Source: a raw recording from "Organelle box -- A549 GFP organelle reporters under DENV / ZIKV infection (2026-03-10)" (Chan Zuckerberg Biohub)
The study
Live A549 human lung adenocarcinoma cells, each well carrying one GFP-tagged organelle marker, were imaged every 6 h on a spinning-disk confocal in Dengue-infected, Zika-infected and two uninfected wells. This marker has 16 Dengue fields (well C3), 15 Zika fields (D3) and 31 uninfected fields (A3, B3).

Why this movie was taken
It is one field of the Dengue well in a systematic collection, not chosen for what it shows, and may be uneventful. Left: GFP-tagged ACTB, marking the actin cytoskeleton, as a maximum projection that may not span the cells' whole depth; gamma 0.7, fixed contrast, and the brightest parts can saturate. Right: label-free phase of the same field, one plane. 0.353 µm per pixel. Only four frames, at 0, 6, 12 and 18 h after the first; filming began a few hours after virus was added, dose not given. No channel reports which cells are infected. Cells can move, divide or detach unseen between frames. Bleaching, drift and focus are uncorrected. Fields of one well may overlap and are not independent replicates.

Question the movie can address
In a well given Dengue virus, do the ACTB signal, cell shape or cell number change over 18 h, and does any change differ from uninfected wells?

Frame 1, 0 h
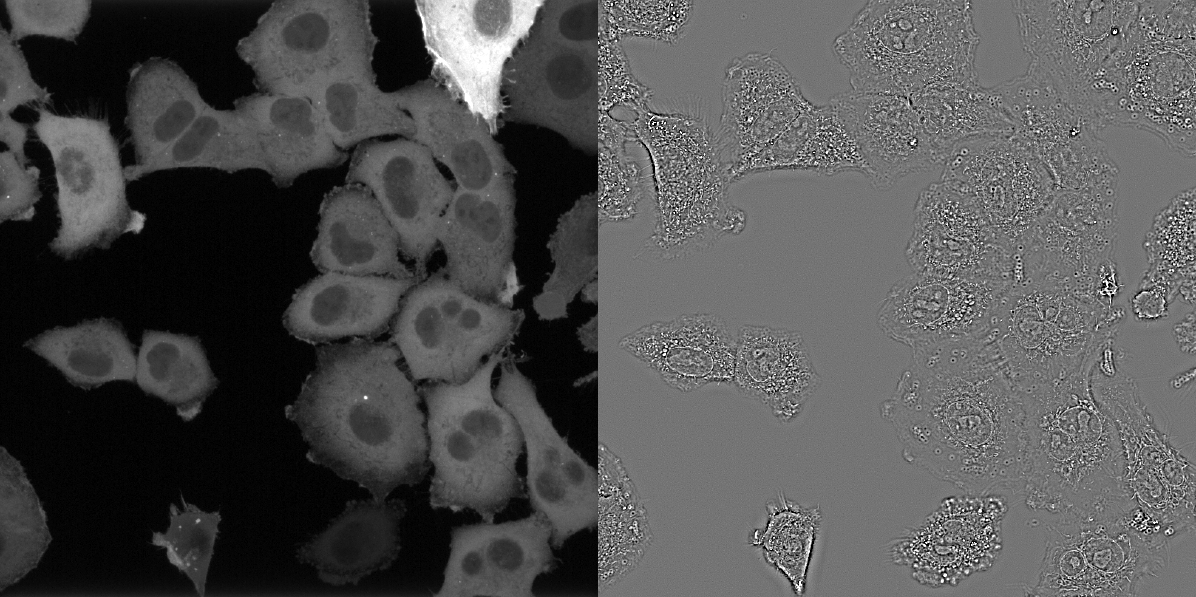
These A549 lung epithelial cells carry GFP-tagged β-actin, which cycles between soluble monomer and filaments. Filaments assembled under the membrane push out lamellipodia and filopodia, while myosin-linked bundles and cortex hold the cell's shape and tension. Dengue replicates on remodelled ER membranes, and work in other cells implicates actin in its entry and later traffic. The experiment asks whether infection, or the stress it causes, alters this cytoskeleton, cell spreading or survival.

At this first time point, already hours after virus was added, most cells are well spread and attached, in a loose island with open substrate around it. Much of the tagged actin appears to be soluble: it fills the cytoplasm evenly, leaves nuclei dark, and shows few stress fibres. Filaments are evident mainly at the margins, as short spikes, small ruffles and thin strands bridging neighbours. One cell is far brighter, probably from higher expression of the tag. Several cells hold two or three nuclei or nuclear lobes, plausibly the result of faulty division in this tumour line rather than of virus. One small, angular cell with actin puncta looks contracted and may be stressed or poorly attached. Nothing here identifies infected cells, so this is only the baseline.

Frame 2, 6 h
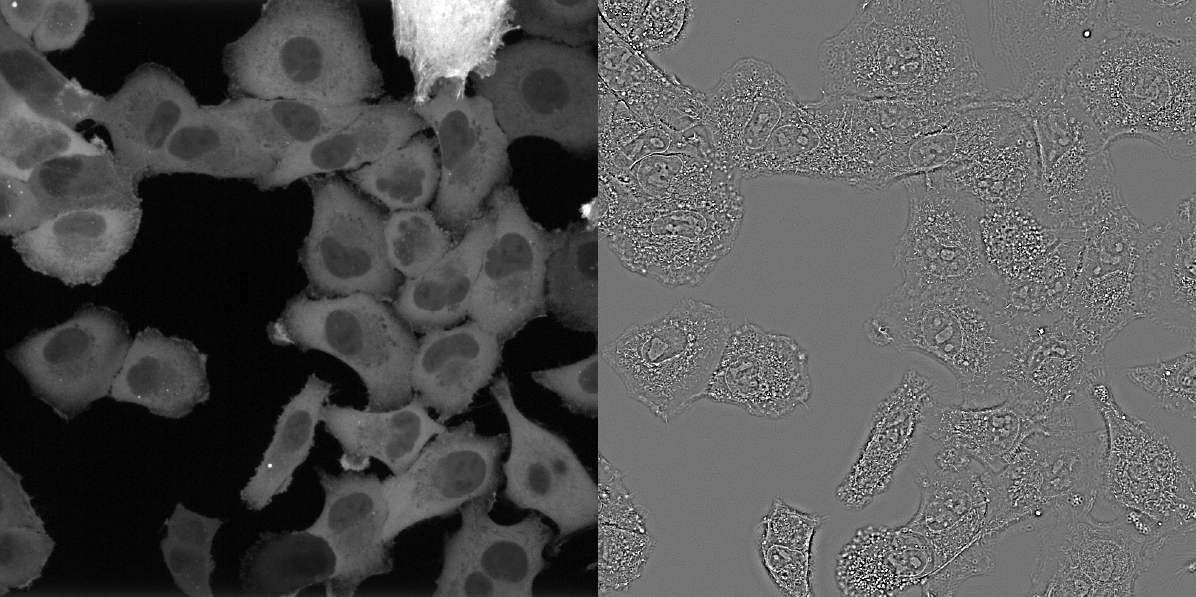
The cells stay adherent and motile, and over six hours they spread and reorganise the island rather than round up or come off. That needs continued actin turnover, with assembly at leading edges and myosin-driven retraction at the rear. Neighbours have shifted relative to one another, cells have gathered into a tighter, overlapping group at the left margin, and tapered cells trail thin tails. Several cells carry compact, actin-rich ruffles at a free edge, while most tagged actin remains diffuse with few stress fibres. A narrow cell with a bright punctum may be the broad cell that held one before, or a daughter of it; six-hour gaps prevent certain tracking.

The field is somewhat more crowded: cells cover about 64% of it, up from 55%, through immigration, division, spreading or a mix, though no mitosis was caught. Where the small angular cell sat there is now a larger, dimmer outline holding two nuclei, its bright ruffle gone and only faint puncta left. It has probably recovered and either divided or was binucleate with one nucleus hidden. Inside the patch, a small compact cell with a lobed nucleus and granular cytoplasm lies against a neighbour with a two-lobed nucleus; it may be poorly spread or squeezed by its neighbours. Migration like this is ordinary for A549 cells, so nothing here points to a Dengue effect.

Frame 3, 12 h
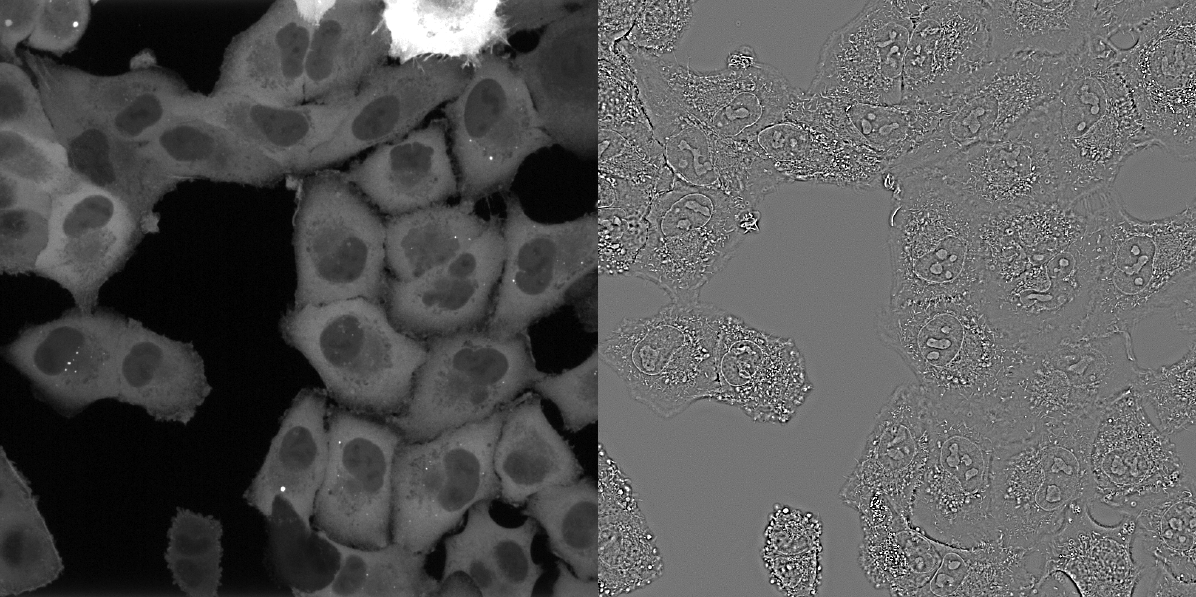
The cells on the right have consolidated from a loose, tapered group into a closer epithelial patch. They have broadened and now meet along fairly straight borders, and two conspicuous ruffles there are gone. Contact probably restrained protrusion locally while cortical tension and adhesion shaped the shared edges; adhesion proteins are not labelled. The narrow cell with the bright punctum appears to have spread and joined them, still carrying it, so its elongated shape was probably migratory. The compact granular cell has also spread: it and its neighbour now share a rounded outline, each half with a lobed nucleus and a faint border still running between them.

At the top, two nuclei flank a new boundary where one large cell sat, suggesting an unseen division. In the isolated pair on the left, by contrast, the ACTB-marked border has faded, though a short seam persists in phase. Bright actin puncta are more evident in a few cells, perhaps vesicle-associated actin or tag aggregates. Paler, vesicle-rich zones beside some nuclei exclude soluble actin, as crowded organelles would; they cannot be identified as Dengue replication sites. The isolated binucleate outline below and the cell at the lower left corner are now fringed with small round knobs, probably membrane blebs pushed out where the cortex yields to pressure. One dim cell had such knobs at the start, so they are not new to the field. There is no widespread rounding or loss, nor a clear infection effect.

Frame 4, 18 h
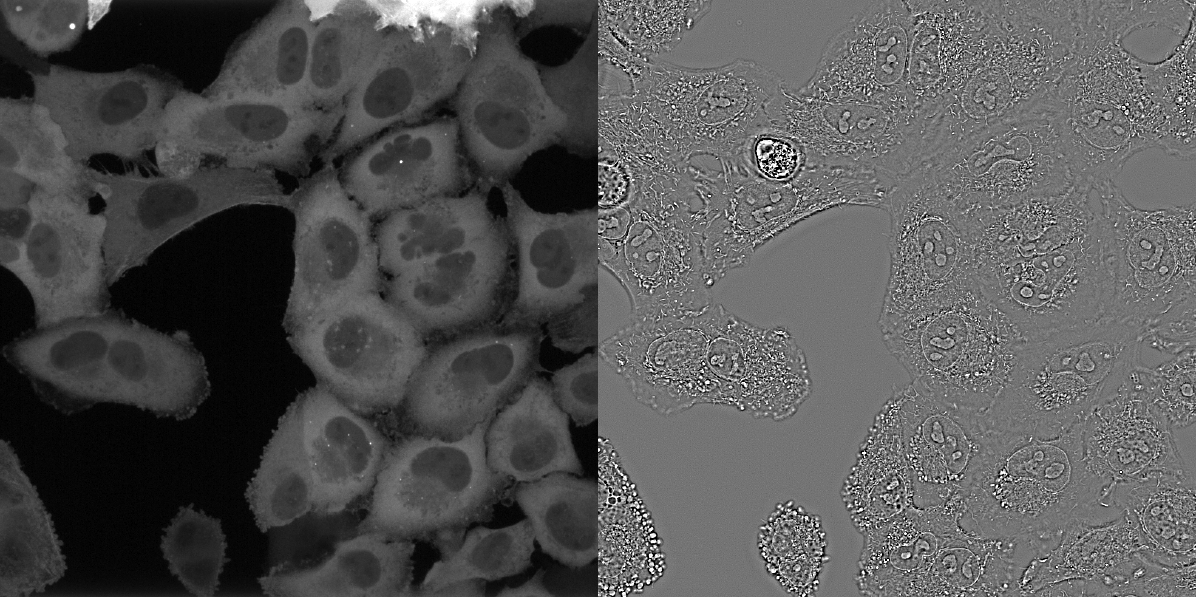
The strip of cells at upper left has opened, probably because one of its cells was lost. Its middle nucleus is missing, and at about that place lies a round, refractile, vacuolated body roughly 14 µm across, with mottled ACTB and no clear nucleus. A cell that died and shrank fits best; mitotic rounding cannot be excluded but would not be expected to leave ACTB so patchy. A second refractile round body lies at the left margin in phase only, with no matching ACTB pattern, so its nature is unclear.

Below the body, a dim cell that is probably the one beside the left-hand group at 12 h now spans from there to the epithelial patch. Its free edge is a smooth concave arc lined with filamentous ACTB, the form expected where a contractile actomyosin bundle pulls between two adhesions; in other epithelia actin cables assemble at concave edges (PMC10482382). Thin actin strands across the new gap to its upper neighbour are probably retraction fibres or stretched contacts.

In the left pair the last seam is gone and the nuclei have drawn from about 30 to 18 µm apart, while the puncta have vanished. The two lobed nuclei in the patch stay in well-spread cytoplasm, favouring abnormal division over apoptosis, although the border between them is now hard to see. Round knobs now also fringe the lower free edge of the patch.

Most cells remain spread with diffuse ACTB, covering about 73% of the field. Remodelling dominates, without widespread cell loss; none of it can be attributed to Dengue from this field.

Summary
These A549 cells use actin assembly at free edges to spread and crawl, and actomyosin contraction to hold tension between adhesions and across contacts. At 0 h they formed a loose island, with mostly diffuse ACTB, short marginal spikes and few stress fibres. By 6 h they had rearranged: cells gathered on the left, while others narrowed and ruffled at free edges. By 12 h those on the right had packed into a closer patch with straighter borders and fewer conspicuous ruffles, as expected when contact limits protrusion; a boundary between two nuclei at the top suggested an unseen division. By 18 h the upper-left strip had opened where one nucleus went missing, beside a round, vacuolated body that is probably a dying cell. A neighbour bridged to the patch along a concave, ACTB-lined edge, probably contractile, with thin strands across the gap. Round knobs, probably blebs, fringed one dim cell at 0 h and several cells by 18 h. Most cells stayed spread and attached.

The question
This movie answers it partly. Cell shape and arrangement changed, and cells went from covering about 55% of the field to 73%, through division, immigration, spreading or a mix. ACTB stayed mainly diffuse; its median level fell slightly late on. One probable death is too few to show virus-induced killing. Three uninfected fields from two wells show no contrasting pattern: coverage rose from 37 to 56%, 47 to 62% and 37 to 63%, median ACTB dipped similarly, and ruffles, concave edges, blebs, puncta and lobed or multiple nuclei all appear. Two other Dengue fields also filled in, from 63 to 77% and 56 to 70%. So no Dengue effect is evident, but these few fields are not independent replicates and could not exclude a small one. Infected cells are unmarked, and early infection can be silent: A549 cells fully infected with Dengue showed no obvious shape difference from mock at 28 h (PMC3966871).

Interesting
1. Two left-hand cells, separated by a border at 0 and 6 h and by only a short seam at 12 h, share one outline by 18 h, their nuclei about 18 µm apart instead of 30. They could be fused, daughters whose division failed late, or overlapping cells. Confidence in a merger is low to moderate. A membrane label, z-stacks and 10-minute imaging would distinguish these.

2. Two abutting patch cells, each with a lobed nucleus, are clearly separate at 6 h, keep a faint border at 12 h and are hard to tell apart at 18 h. The nuclear abnormality is clear; failed division is a guess, and whether the cells merged or only overlap is open. Such nuclei occur at 0 h and in uninfected fields, so a tumour-line trait is likely. DNA, tubulin and membrane labels would test this.

3. ACTB-poor, vesicle-rich zones and small puncta appear beside some nuclei, most plainly at 12 and 18 h. Uninfected fields have both, so ordinary organelles and tag aggregates are the likelier reading, and virus-remodelled membrane the less likely. Confidence is low. Staining for dsRNA or NS3, lipid and endosomal markers in both conditions would identify them.

